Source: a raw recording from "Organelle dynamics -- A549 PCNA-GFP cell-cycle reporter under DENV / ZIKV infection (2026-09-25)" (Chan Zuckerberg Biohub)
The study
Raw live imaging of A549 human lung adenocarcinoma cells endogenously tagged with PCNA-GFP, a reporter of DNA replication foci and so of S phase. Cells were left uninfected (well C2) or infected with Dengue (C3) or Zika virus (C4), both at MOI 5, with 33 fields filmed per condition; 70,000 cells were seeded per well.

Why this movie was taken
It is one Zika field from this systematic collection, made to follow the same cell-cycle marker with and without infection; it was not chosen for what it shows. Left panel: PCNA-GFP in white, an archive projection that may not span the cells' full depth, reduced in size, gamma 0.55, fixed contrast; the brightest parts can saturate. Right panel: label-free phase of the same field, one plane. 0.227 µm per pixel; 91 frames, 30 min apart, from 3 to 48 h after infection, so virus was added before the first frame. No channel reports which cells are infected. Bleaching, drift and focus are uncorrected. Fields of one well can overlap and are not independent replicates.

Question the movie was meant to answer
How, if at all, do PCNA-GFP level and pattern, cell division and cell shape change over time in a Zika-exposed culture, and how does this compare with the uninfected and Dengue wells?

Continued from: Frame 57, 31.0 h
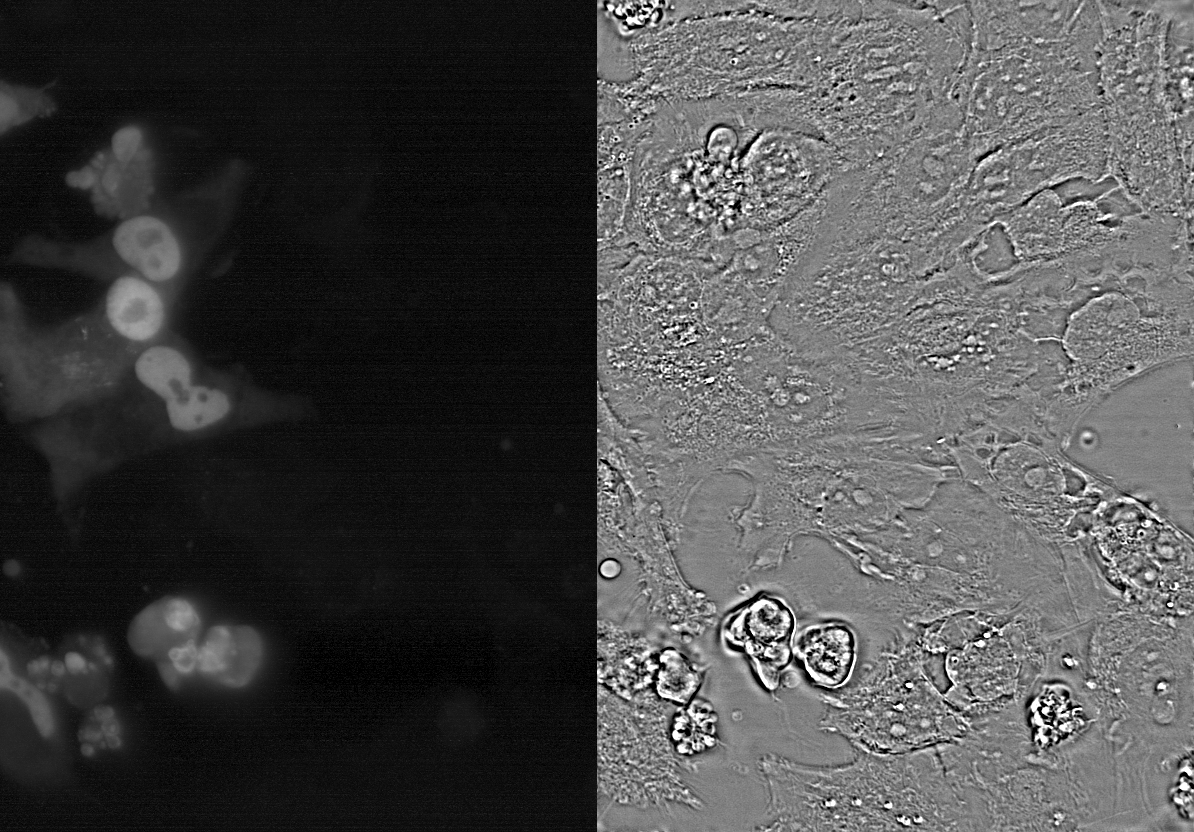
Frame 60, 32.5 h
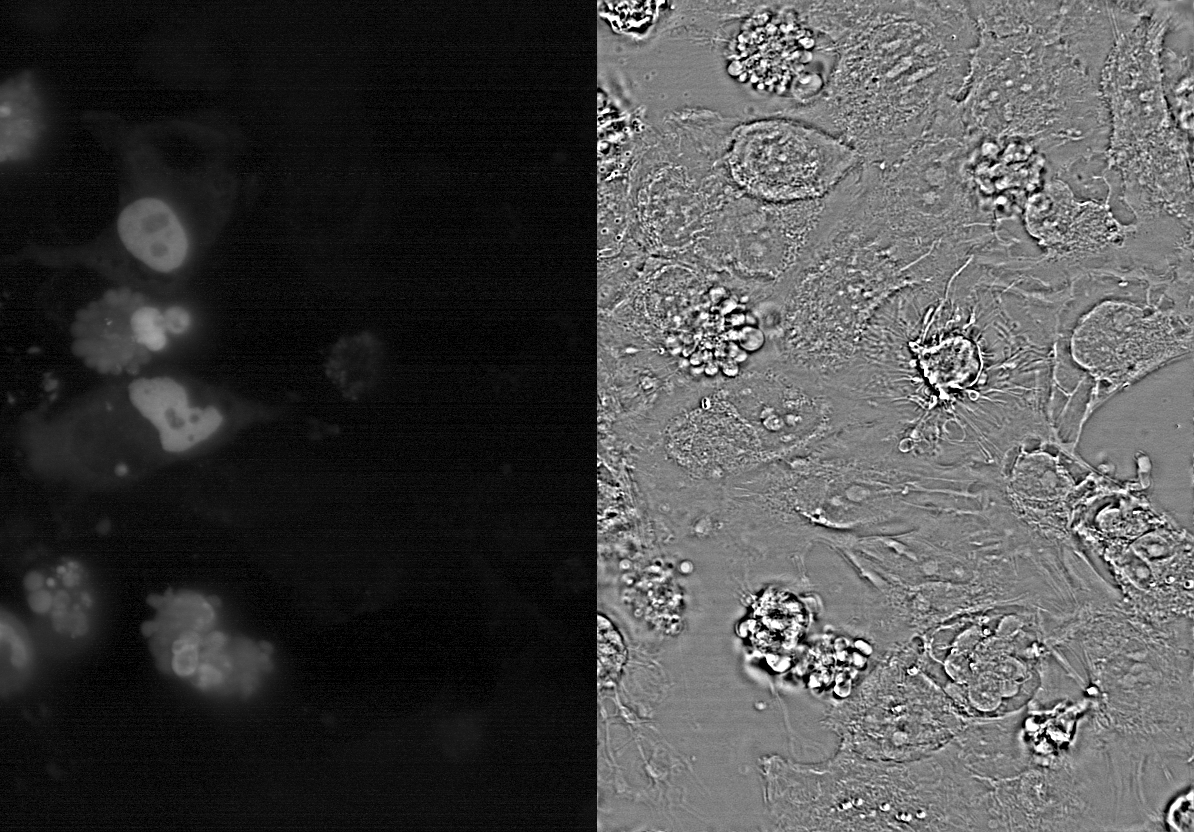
The persistently smooth tagged cell now dies, having shown no S phase in the 29 h it was followed. Its round nucleus keeps even PCNA around a nucleolar gap until 32.0 h. By 32.5 h the whole spread cell has drawn into a rosette of dim, PCNA-containing blebs around a few brighter bodies, probably nuclear fragments still holding PCNA. Beside the second dying cell, its sister with the elongated nucleus follows. It is intact at 31.5 h, draws back by 32.0 h, and at 32.5 h is a rounded cell with a curved nucleus, about 19 h after birth. This could be early apoptosis.

The first dying pair, smooth at 31.0 h, blebs again, the right body by 32.0 h and both by 32.5 h. Their earlier rounding was therefore a pause; renewed blebbing suggests that actomyosin is still active and energy remains.

Untagged cells join in: one near the top blebs by 32.0 h and one at the upper right by 32.5 h. A central cell shrinks onto dense retraction fibres by 32.0 h; its ragged outline favours death, but mitosis is not excluded.

The upper and lobed nuclei stay intact, though the lobed cell's margins retract. Spreading death fits late Zika injury, but light or culture stress are not excluded.

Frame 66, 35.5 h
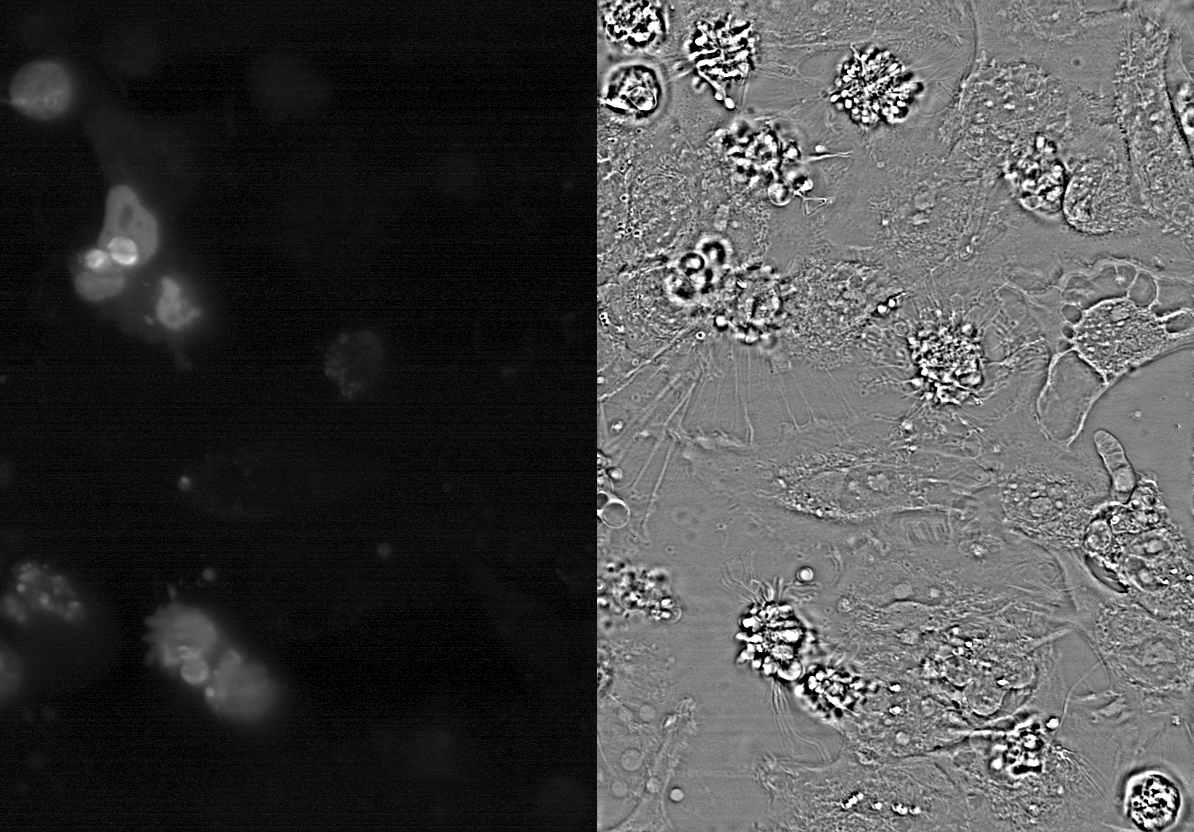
The lobed tagged cell now dies as well, about 20 h after its birth, leaving the upper nucleus as the only clearly intact tagged one. Its nucleus keeps smooth PCNA until 35.0 h. By 35.5 h the cell has pulled off its lower substrate, leaving long retraction fibres, and its PCNA is packed into a small irregular mass against the dying neighbour. This fits apoptotic contraction, again without S-phase foci. The survivor's nucleus narrows at the same moment, perhaps squeezed or dragged by these bodies, or starting to contract itself.

The neighbour that collapsed at 32.5 h stops vigorous blebbing: by 34.0 h its rosette is one dim body with two bright, rimmed spheres, probably condensed nuclear fragments. Retained PCNA argues against full lysis.

The untagged oval cell blebs by 33.5 h, so its rounding was a prelude to death. A flat cell beside it becomes a rosette by 34.0 h. The ragged central cell blebs by 35.5 h after about 3.5 h without cleaving, favouring death over mitosis. Infection as the cause remains unproven.

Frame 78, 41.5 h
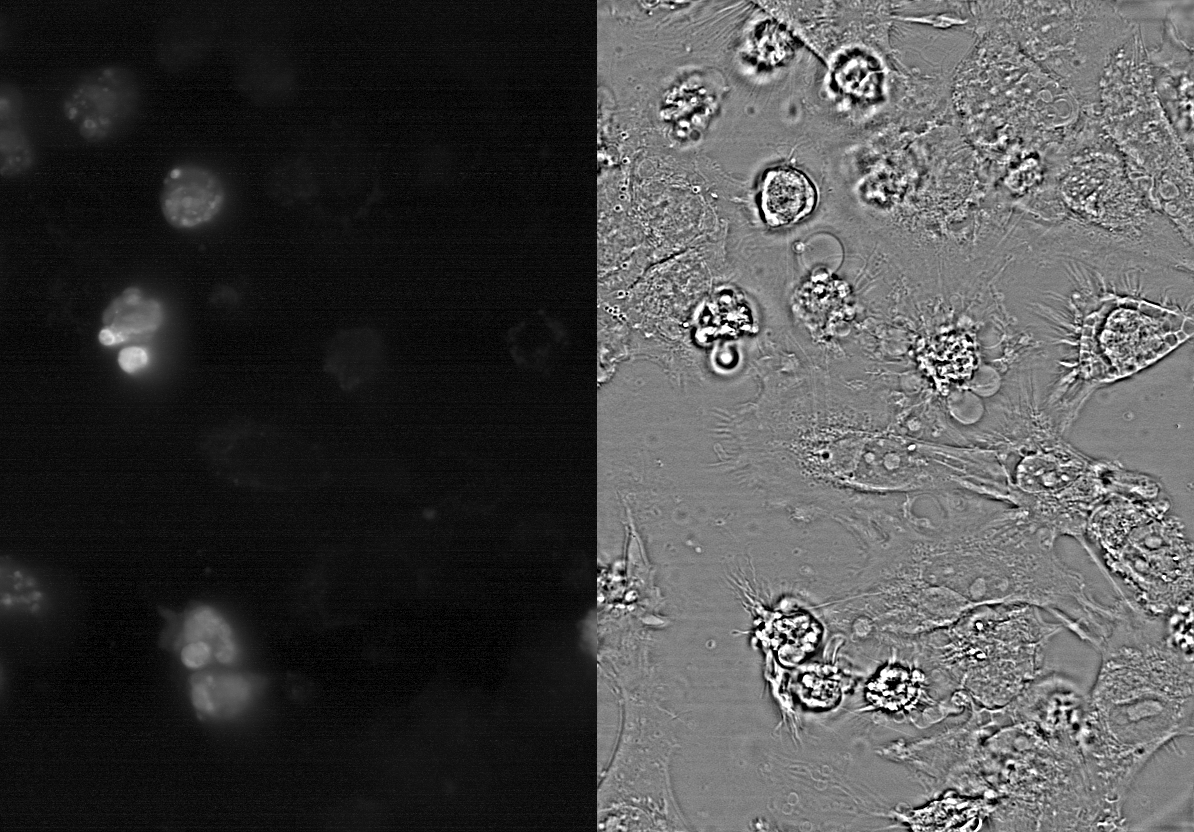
The last clearly intact tagged cell now dies, so PCNA can no longer report the cell cycle in this field. Its nucleus broadens again by 37.5 h, so its earlier narrowing was probably passing deformation. It is drawn to a point but still recognisable at 39.0 h, collapses by 39.5 h, about 24 h after its birth, breaks into PCNA-containing blebs by 40.5 h and rounds up by 41.5 h, consistent with apoptosis. No clear tagged nucleus has shown replication foci since S phase ended at about 13.5 h, so these cells died without visibly re-entering it.

The lobed cell becomes a bleb rosette by 36.5 h, confirming its death, then probably drifts away as its anchorage fails. Its neighbour's bright spheres persist and one separates, as compact apoptotic fragments would.

Two untagged dying cells grow large, clear membrane blisters, the ragged central one from about 37 h, suggesting failing osmotic control and perhaps secondary necrosis. Blisters alone do not prove death: the right-hand cell rounds with two of them at 39.5 h, then partly respreads with clear chambers around its granular core. An untagged cell beside the first dying pair becomes a rosette by 40.0 h, and others contract near the bottom by 40.5 h. Several flat untagged cells keep nucleoli, so death remains uneven.

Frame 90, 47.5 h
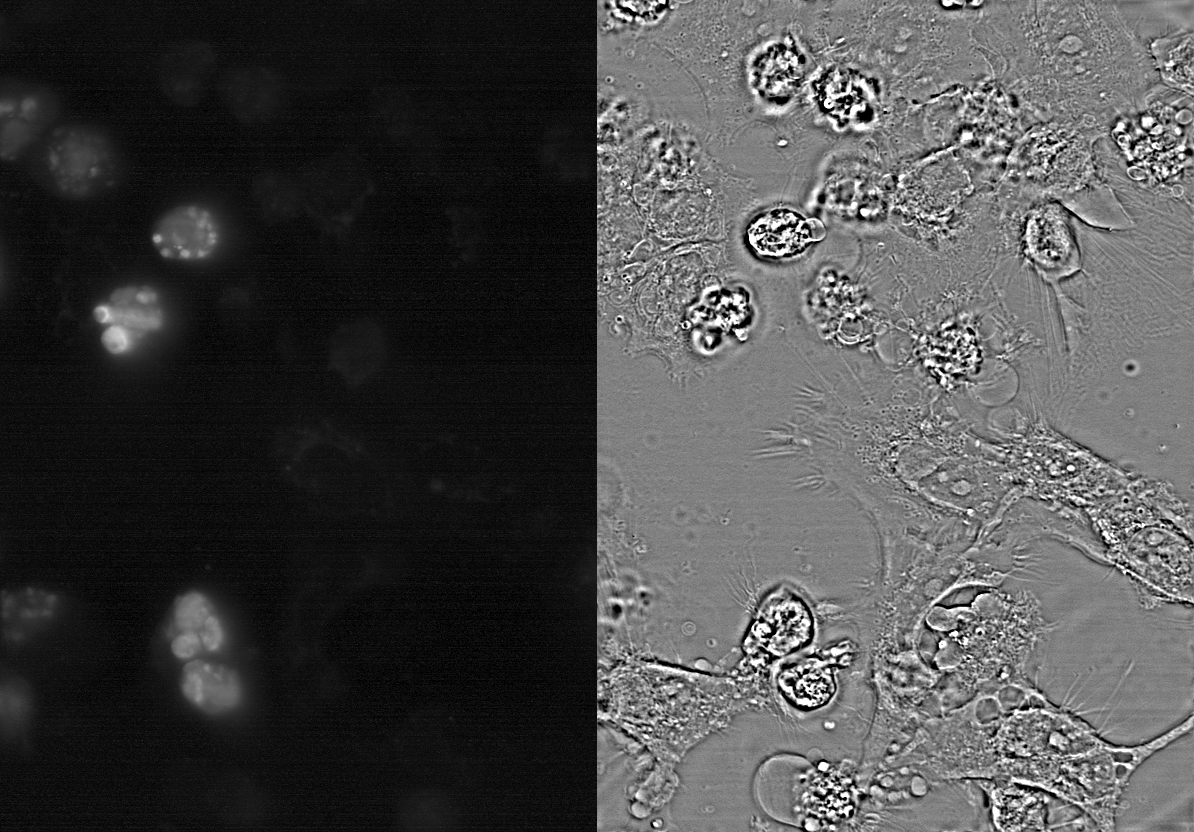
The tagged cells have reached a slow, late stage of apoptosis, while some untagged neighbours stay alive. In the last tagged cell to die, PCNA gathers into small bright bodies at the periphery by 42.5 h, and these persist to 47.5 h. They look like S-phase foci, but the cell is rounded and dead or dying, so they are more likely apoptotic fragments than replication. The first dying pair still holds PCNA in lobed bodies about 19 h after collapse, so its contents have not fully leaked out.

Untagged cells keep dying unevenly. New rosettes appear near the top right by 42–43 h. The one contracting at the bottom is a compact blebbing ball by 43.5 h and carries a large clear blister by 47.5 h, again suggesting secondary necrosis. The right-hand cell rounds at 42.5 h, loses its clear chambers and lies flat by 44.0 h without cleaving, but by 47.5 h it has contracted again to a small oval on retraction fibres, so its recovery was only temporary.

Central flat cells retain nucleoli, and another spreads into the lower-left opening by 46.5–47.5 h, so motility survives. I see no clear division. Survivors may be uninfected or protected: in A549 cells, interferon responses through RIG-I limit Zika-induced apoptosis [PMC7349056]. This field cannot distinguish these.

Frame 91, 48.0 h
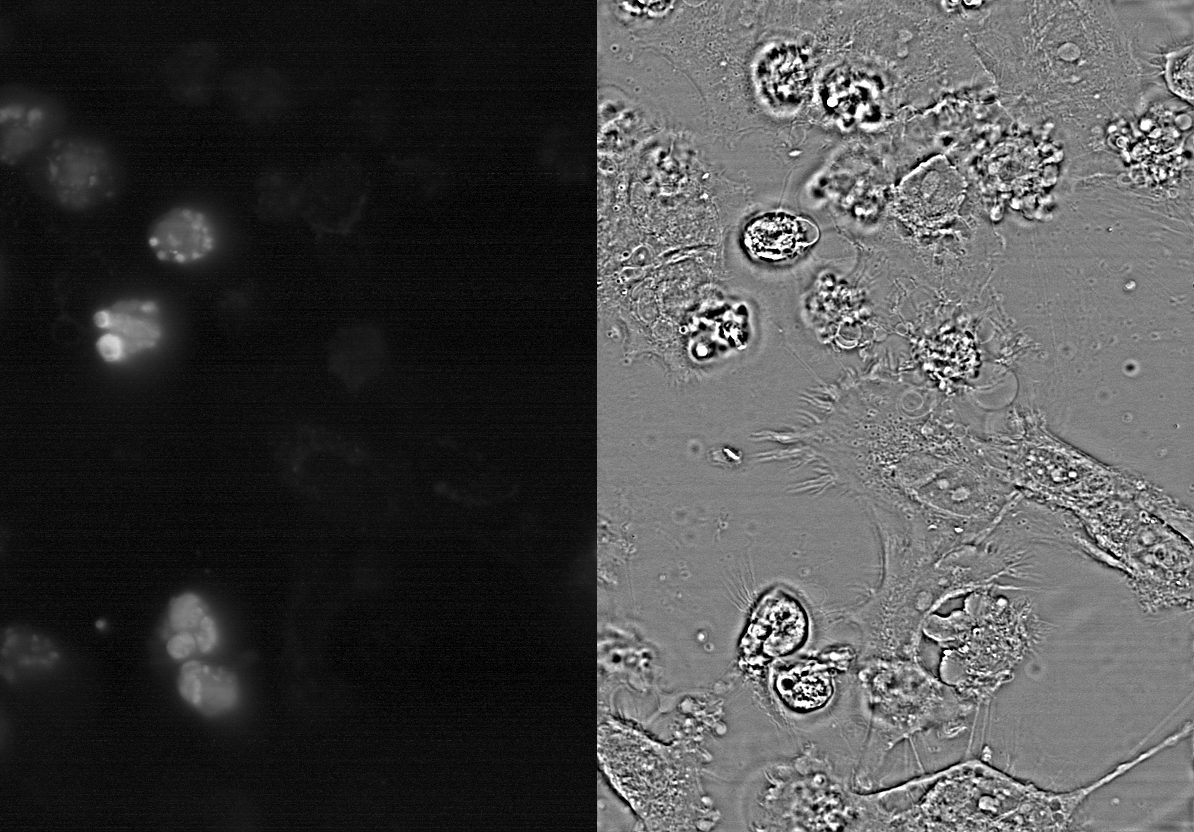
Death overtakes more untagged cells in this final interval. The right-hand cell that had contracted again is no longer at its site, and a large rosette of blebs now lies beside it. It probably collapsed into that mass, perhaps with a granular neighbour. The cell that had spread into the lower-left opening draws back beside a cluster of blebs, and a broad cell at the bottom contracts, stretching thin strands to its neighbour. Retraction alone does not prove that either will die. The large blister on the bottom dying cell is gone and its body looks looser, consistent with membrane rupture, although detachment is possible.

The dead tagged cells keep their PCNA-containing fragments. The central flat cell retains nucleoli and a fringed edge, so survival remains uneven. Here, four tagged cells completed S phase and divided, and the daughters that could be followed died without visible S-phase re-entry, as did one cell that was smooth from the start; infection as the cause is not shown by anything in this field.

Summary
PCNA clamps gather at sites of DNA copying, so their foci mark S phase. In this field, cells first cycled and later died. At 3 h the sheet was spread and motile, and four tagged nuclei were replicating. Their fine foci coarsened by 9–12.5 h and dispersed between about 10.5 and 13.5 h, as expected when replication ends and clamps unload. All four cells divided between 13 and 16.5 h, after a G2 of roughly 1–3 h. PCNA spread through each cell at envelope breakdown and returned to the daughter nuclei as import resumed. Untagged cells divided often until about 20.5 h, and one more divided at 24.5–25 h.

From about 17.5 h, clear tagged nuclei stayed smooth and G1-like. PCNA-poor perinuclear zones appeared by 23 h, and some untagged cells looked stressed or dying by 27 h. Tagged cells collapsed one after another, probably by apoptosis, from 28.5 h to about 40 h. Untagged deaths continued unevenly, some with membrane blisters suggesting secondary necrosis, and some contractions were temporarily reversed. A few flat cells remained at 48 h.

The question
Partly. PCNA went from fine foci (3.0 h) to coarse foci (12.5 h), then to smooth nuclear signal without visible S-phase re-entry (20.5 h), and finally to fragments in dead or dying cells (31.0–48.0 h). No division was clear after 25 h, and spread cells gave way to blebbing, rounded ones. Total PCNA level cannot be judged, because dilution, rounding, saturation and bleaching all alter brightness.

Three uninfected fields differ. Six daughters there regained foci about 5.5–9 h after division, three nuclei smooth at 3 h had foci by 21, 27 and 30 h, and the sheets stayed largely intact to 48 h. Here, seven daughters lived about 12–24 h without foci. One Dengue field also showed no clear replicating nucleus after about 24 h, and some deaths. Another Zika field had a cell with foci at 21–30 h, so S-phase entry is not abolished. The contrast supports late, virus-associated G1 lengthening and death, but infection is unmarked, each condition is one well, and few cells were followed.

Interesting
1. Tagged daughters died 12–24 h after division without visible S-phase foci, longer than the G1 of uninfected daughters. They may have been held in G1 by ER stress or interferon signalling, or have been dying slowly. Confidence in a longer G1 is moderate; in its viral cause, low to moderate. Test: time G1 across all fields, adding CDK2 and p21 reporters and an infection marker.

2. PCNA-poor, granular zones grew beside nuclei, one of them deeply lobed, before those cells died. Zika replication vesicles cluster on one side of the nucleus in A549 cells [PMC13288479], so they could be viral factories, or ordinary centrosomal organelles or overlapping neighbours. The zones are clear; their identity is uncertain. Test: stain for NS3, dsRNA, ER and centrosomes, or use correlative electron microscopy.

3. The largest cell's daughters collapsed within the same 30 min, paused their blebbing, resumed it, and held PCNA about 19 h later. Shared inheritance or contact could explain the timing, and delayed lysis the retention. The timing is clear; its cause is unknown. Test: image caspase reporters and membrane-impermeant dye across many sister and neighbour pairs, with caspase inhibitors.

